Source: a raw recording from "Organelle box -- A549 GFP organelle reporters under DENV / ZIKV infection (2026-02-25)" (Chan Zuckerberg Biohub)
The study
Live A549 human lung adenocarcinoma cells, each well carrying one GFP-tagged organelle marker (EDC4, MAP1LC3B, NCLN, ATP1B3 or GOLGA2), were imaged in 3D every 6 hours on a spinning-disk confocal, in two uninfected wells, one Dengue-infected well and one Zika-infected well. For this marker there are 18 uninfected, 9 Dengue and 9 Zika fields.

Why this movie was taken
It is one uninfected control field (well B2), for comparison with infected wells; it was not chosen for what it shows. Left: GFP-tagged MAP1LC3B (a marker for autophagosomes), a maximum projection that may not span the cells' whole depth, reduced in size, gamma 0.7, fixed contrast; the brightest parts can saturate. Right: label-free phase, one plane, reconstructed from brightfield. Scale 0.352 µm per pixel. Only 4 frames, at 0, 6, 12 and 18 h after the first, so cells can move, divide or detach unseen between frames. No virus was added; no channel reports infection, and the predicted nucleus and membrane channels are not shown. No correction for bleaching, drift or focus was added. Fields of one well may overlap and are not independent replicates.

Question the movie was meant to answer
Without virus, how do the MAP1LC3B signal, its distribution, and the cells' shape and number compare across 18 h?

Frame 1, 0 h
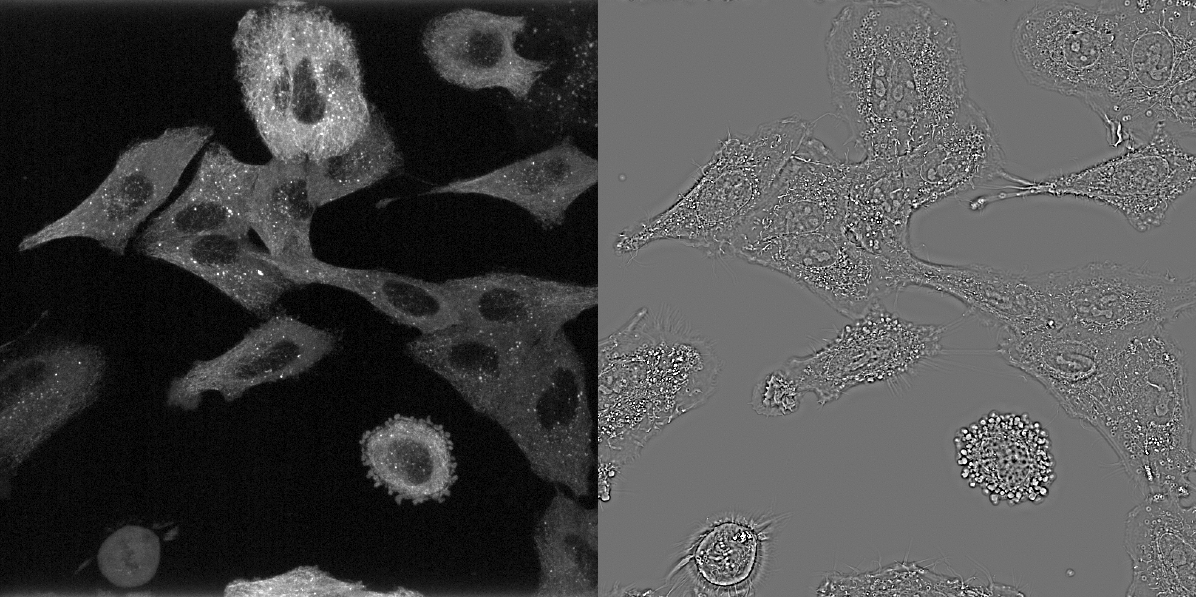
These A549 lung epithelial cells carry GFP-tagged LC3B, a small protein that cycles between a soluble pool and autophagosome membranes. When a cell builds an autophagosome, LC3 is joined to a lipid and concentrates as a punctum; fusion with a lysosome then destroys the inner cargo, and acid dims the GFP. Puncta number therefore reflects formation minus clearance, not flux alone. Dengue and Zika are known to alter autophagy, so this virus-free field asks how much LC3B and cell shape vary unprovoked.

At the start, most cells are spread, adherent and in loose contact, covering about half the field, with LC3B mainly diffuse in the cytoplasm, weaker in the nuclei, and gathered into scattered puncta that suggest modest basal autophagy. The brightest LC3B, probably from higher expression, fills what looks like one large body with two overlapping nuclei; an LC3B ridge between the nuclei and a notch at its base suggest two tightly apposed cells instead. Its fine filamentous texture fits LC3's known microtubule association, though this is not proven here. The puncta could also include protein aggregates or LC3 on other membranes.

Two cells have rounded up. One, still tethered by retraction fibres, has even LC3B except for an irregular central band that excludes it, where rod-like bodies resemble condensed chromosomes, so it is very probably in mitosis. The other is covered in blebs around an apparently intact nucleus, which could mean stress, death or poor attachment.

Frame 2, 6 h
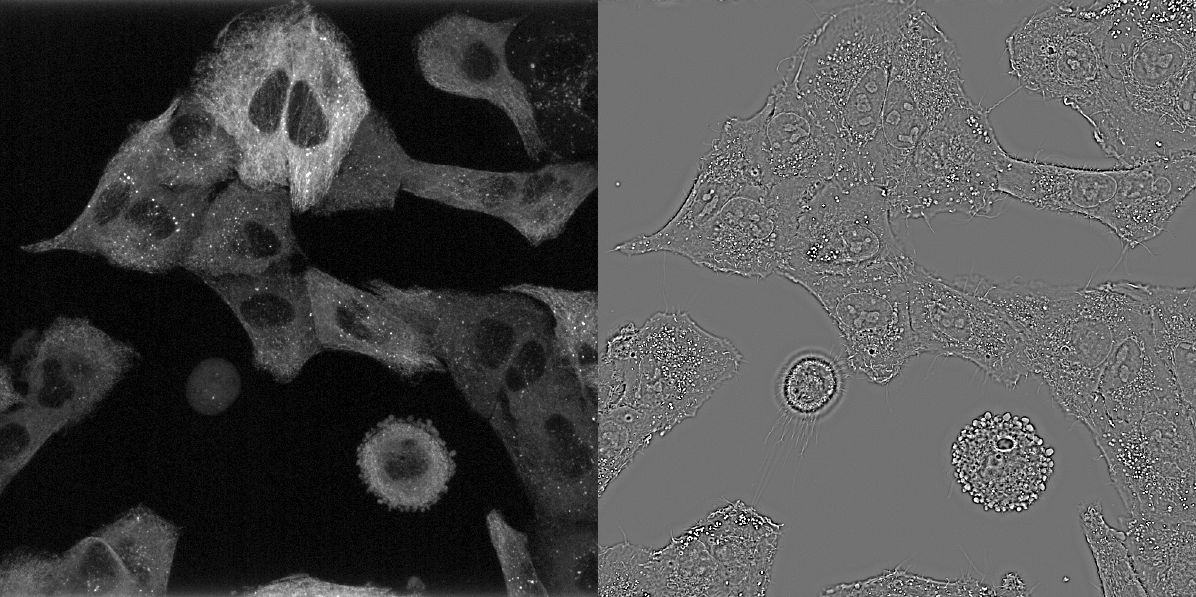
Without virus, these cells keep crawling, re-forming contacts and apparently cycling, while LC3B stays mostly diffuse with scattered puncta. With no field-wide rise, formation and clearance are probably near balance, although six-hour gaps hide turnover. The elongated cell that ended in a thin tail now reaches the main cluster through a broad process.

The fibre-tethered round cell has left its site. Spread cells now lie nearby, perhaps its daughters, but the link is untraceable. Another round cell, with dim, nearly uniform LC3B, stands on long retraction fibres beside the place a spread cell occupied. That cell may have rounded for mitosis, or it may have joined the cluster edge, where a new spread cell lies; the round cell shows no clear chromosome band, so its stage is uncertain.

The blebbing cell persists in place, arguing against the brief blebbing of cytokinesis; it retains most of its LC3B and is no smaller, so it has probably not lysed, though stress or slow death remain possible.

The two brightest cells are now easier to separate: a seam runs between their nuclei to a notch. LC3B's filamentous texture persists in both.

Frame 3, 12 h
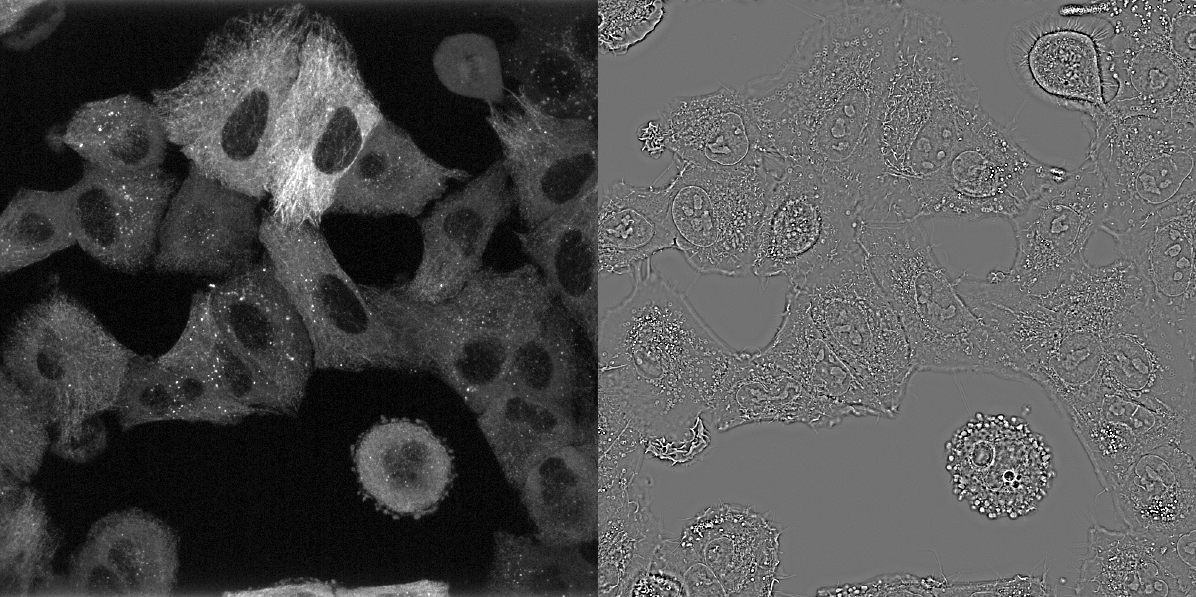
The uninfected cells keep rearranging, closing gaps and dividing or preparing to: spread cells now join the lower-left group to the main cluster, and cells cover about 70% of the field, up from half at the start. LC3B stays mostly diffuse with cell-to-cell differences in puncta. Several cells in the newly joined region are rich in puncta, at about twice the field's average density, but without a field-wide rise this looks like local variation in autophagosome formation and clearance rather than a shared response.

The two brightest cells have moved their nuclei well apart, and their LC3B levels now differ. The filamentous texture persists in both.

The dim round cell is gone; spread cells nearby may include it or its progeny, but parentage is untraceable. Near the upper right, a round cell with retraction fibres stands where a spread cell stood before. Its LC3B is even except for an irregular central zone, where condensed, rod-like bodies lie, so it is very probably in mitosis. In the upper-left cluster, a still-flat cell has lost the usual LC3B-poor nucleus: LC3B is about as strong over its centre as around it, and that centre is coarsely granular inside a dark, contracted outline. It is probably entering mitosis with its nuclear envelope already opening.

The blebbing cell retains its LC3B and has a footprint about 20% larger than at 0 h. A dying cell would more often shrink or leak, so a living but poorly spread, stressed cell is now likelier than slow death.

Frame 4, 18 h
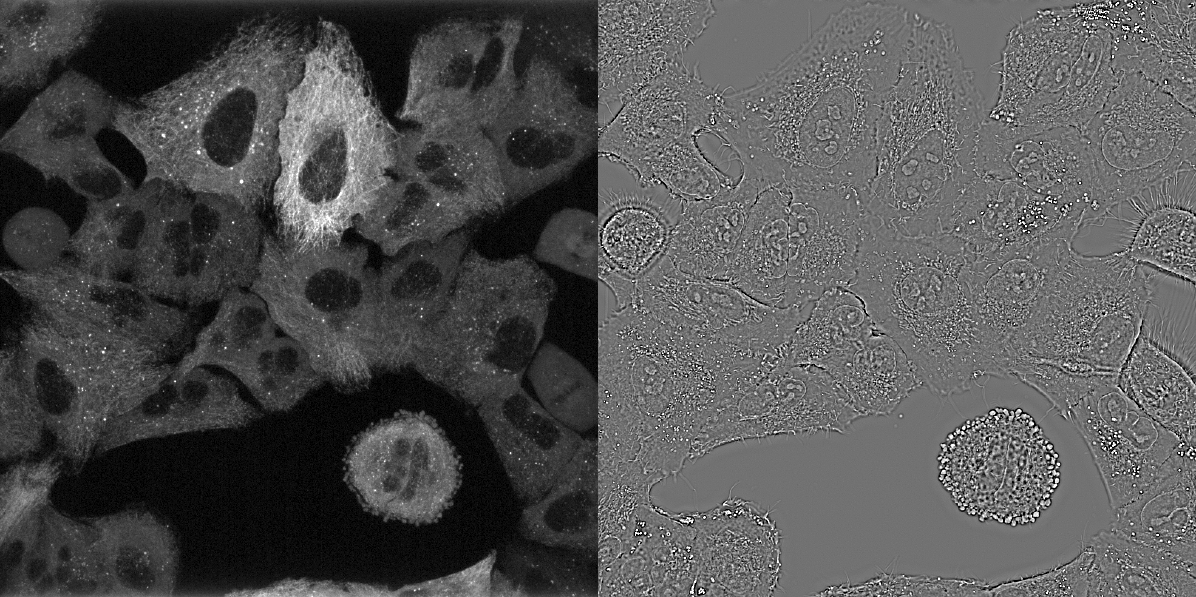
The uninfected cells keep spreading into free space and very probably dividing, so they now cover about 80% of the field and have closed the central gaps, leaving open space mainly around the blebbing cell. Migration could also add cells. Where the flat, apparently mitosis-entering cell lay, two dim cells now meet along a straight border with their nuclei pressed against it like mirror images, as new daughters often sit; this is the field's clearest sign of a division, though the split itself was missed. The fibre-tethered round cell at the upper right has likewise given way to a spread cell or pair with two close nuclei. Three other cells are now rounded with retraction fibres and even LC3B; an LC3B-poor bar across one is probably a metaphase plate.

LC3B puncta still vary cell by cell. The area that was rich in puncta now holds far fewer per cell area, although its cells may have changed places. The left of the two brightest cells has dimmed by roughly a third around its nucleus and carries larger puncta there, perhaps from local autophagosome or autolysosome accumulation. The right one keeps its filamentous LC3B.

The blebbing cell has grown again, its footprint now about half as large again as at 0 h with no loss of LC3B, which argues against death. Its LC3B-poor centre is split into elongated zones on either side of a narrow LC3B ridge, which also shows as a line in phase, much like the border between two apposed cells. It may have divided without spreading, or its nucleus may have lobed or folded.

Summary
LC3B cycles between a soluble pool and autophagosome membranes, where it forms puncta. Puncta number reflects formation minus clearance. In these virus-free A549 cells, LC3B stayed mostly diffuse with scattered puncta, so basal autophagy was probably near balance, although six-hour gaps hide turnover.

At 0 h, the cells formed loose groups covering about half the field. By 6 h, the thin-tailed cell had a broad hold on the cluster. By 12 h, cells bridged to the lower-left group, and by 18 h they had closed the central gaps and covered about 80%. Spreading, migration and probable division all fit this. Rounded cells with even LC3B appeared in every frame, several with LC3B-poor bands that look like condensed chromosomes. The clearest division is inferred between 12 and 18 h: a flat cell whose nucleus had stopped excluding LC3B was replaced by two cells with mirror-image nuclei on a straight border. No split was caught.

The two brightest nuclei belong to neighbouring cells; by 18 h the left cell had dimmed and carried larger puncta. The blebbing cell persisted throughout, grew steadily and kept its LC3B, which argues against slow death.

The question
Largely answered for this field. LC3B remained mainly diffuse and lower in interphase nuclei. Its mean signal per cell-covered area was flat (within about 2%), so the field looks brighter only because cells cover more of it. Puncta per covered area did not rise and, by one threshold, fell from about 16 to 11 per 1000 µm². Three other uninfected fields from the two wells also gained coverage without gaining puncta density. Cell-to-cell differences exceeded any common trend: a puncta-rich group stood out at 12 h, and the left bright cell dimmed by 18 h. Cells became more contiguous. My rough count rises from about 21 to just over 30, including edge cells, so migration contributes to an unknown degree. Uncorrected bleaching, focus and possibly incomplete depth limit intensity comparisons. These few fields cannot measure autophagic flux or show a virus effect.

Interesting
1. The blebbing cell's footprint grows from about 880 to 1,350 µm² over 18 h, its total projected LC3B ends about half as high again, and a ridge then separates elongated LC3B-poor zones in its centre. It could be a living cell that divided without spreading, or one with a lobed or folded nucleus. Growth is clear, the cause uncertain. Test with a DNA dye, a membrane dye, a death dye and imaging every few minutes.

2. Rounded, probably mitotic cells have even LC3B of roughly ordinary brightness but very few puncta. Autophagosome formation is repressed in mitosis in other work, which also warns that LC3 puncta persist for about 30 min and are a poor mitotic readout (PMC7138195). The projection may also miss part of these tall cells. Fairly sure of the pattern in these few cells, unsure of the cause. Test with full-depth stacks, a chromatin marker and an early, short-lived marker such as ATG13 or WIPI2.

3. Near the upper-right edge from 0 to 12 h, spread cells with very little diffuse LC3B contain distinct puncta. These may be weak expressers with mostly membrane-bound LC3B, or autofluorescent lysosomes. Fairly sure of the pattern, unsure of its meaning. Test with untagged cells, a second emission channel and lipidation-deficient LC3B (G120A).

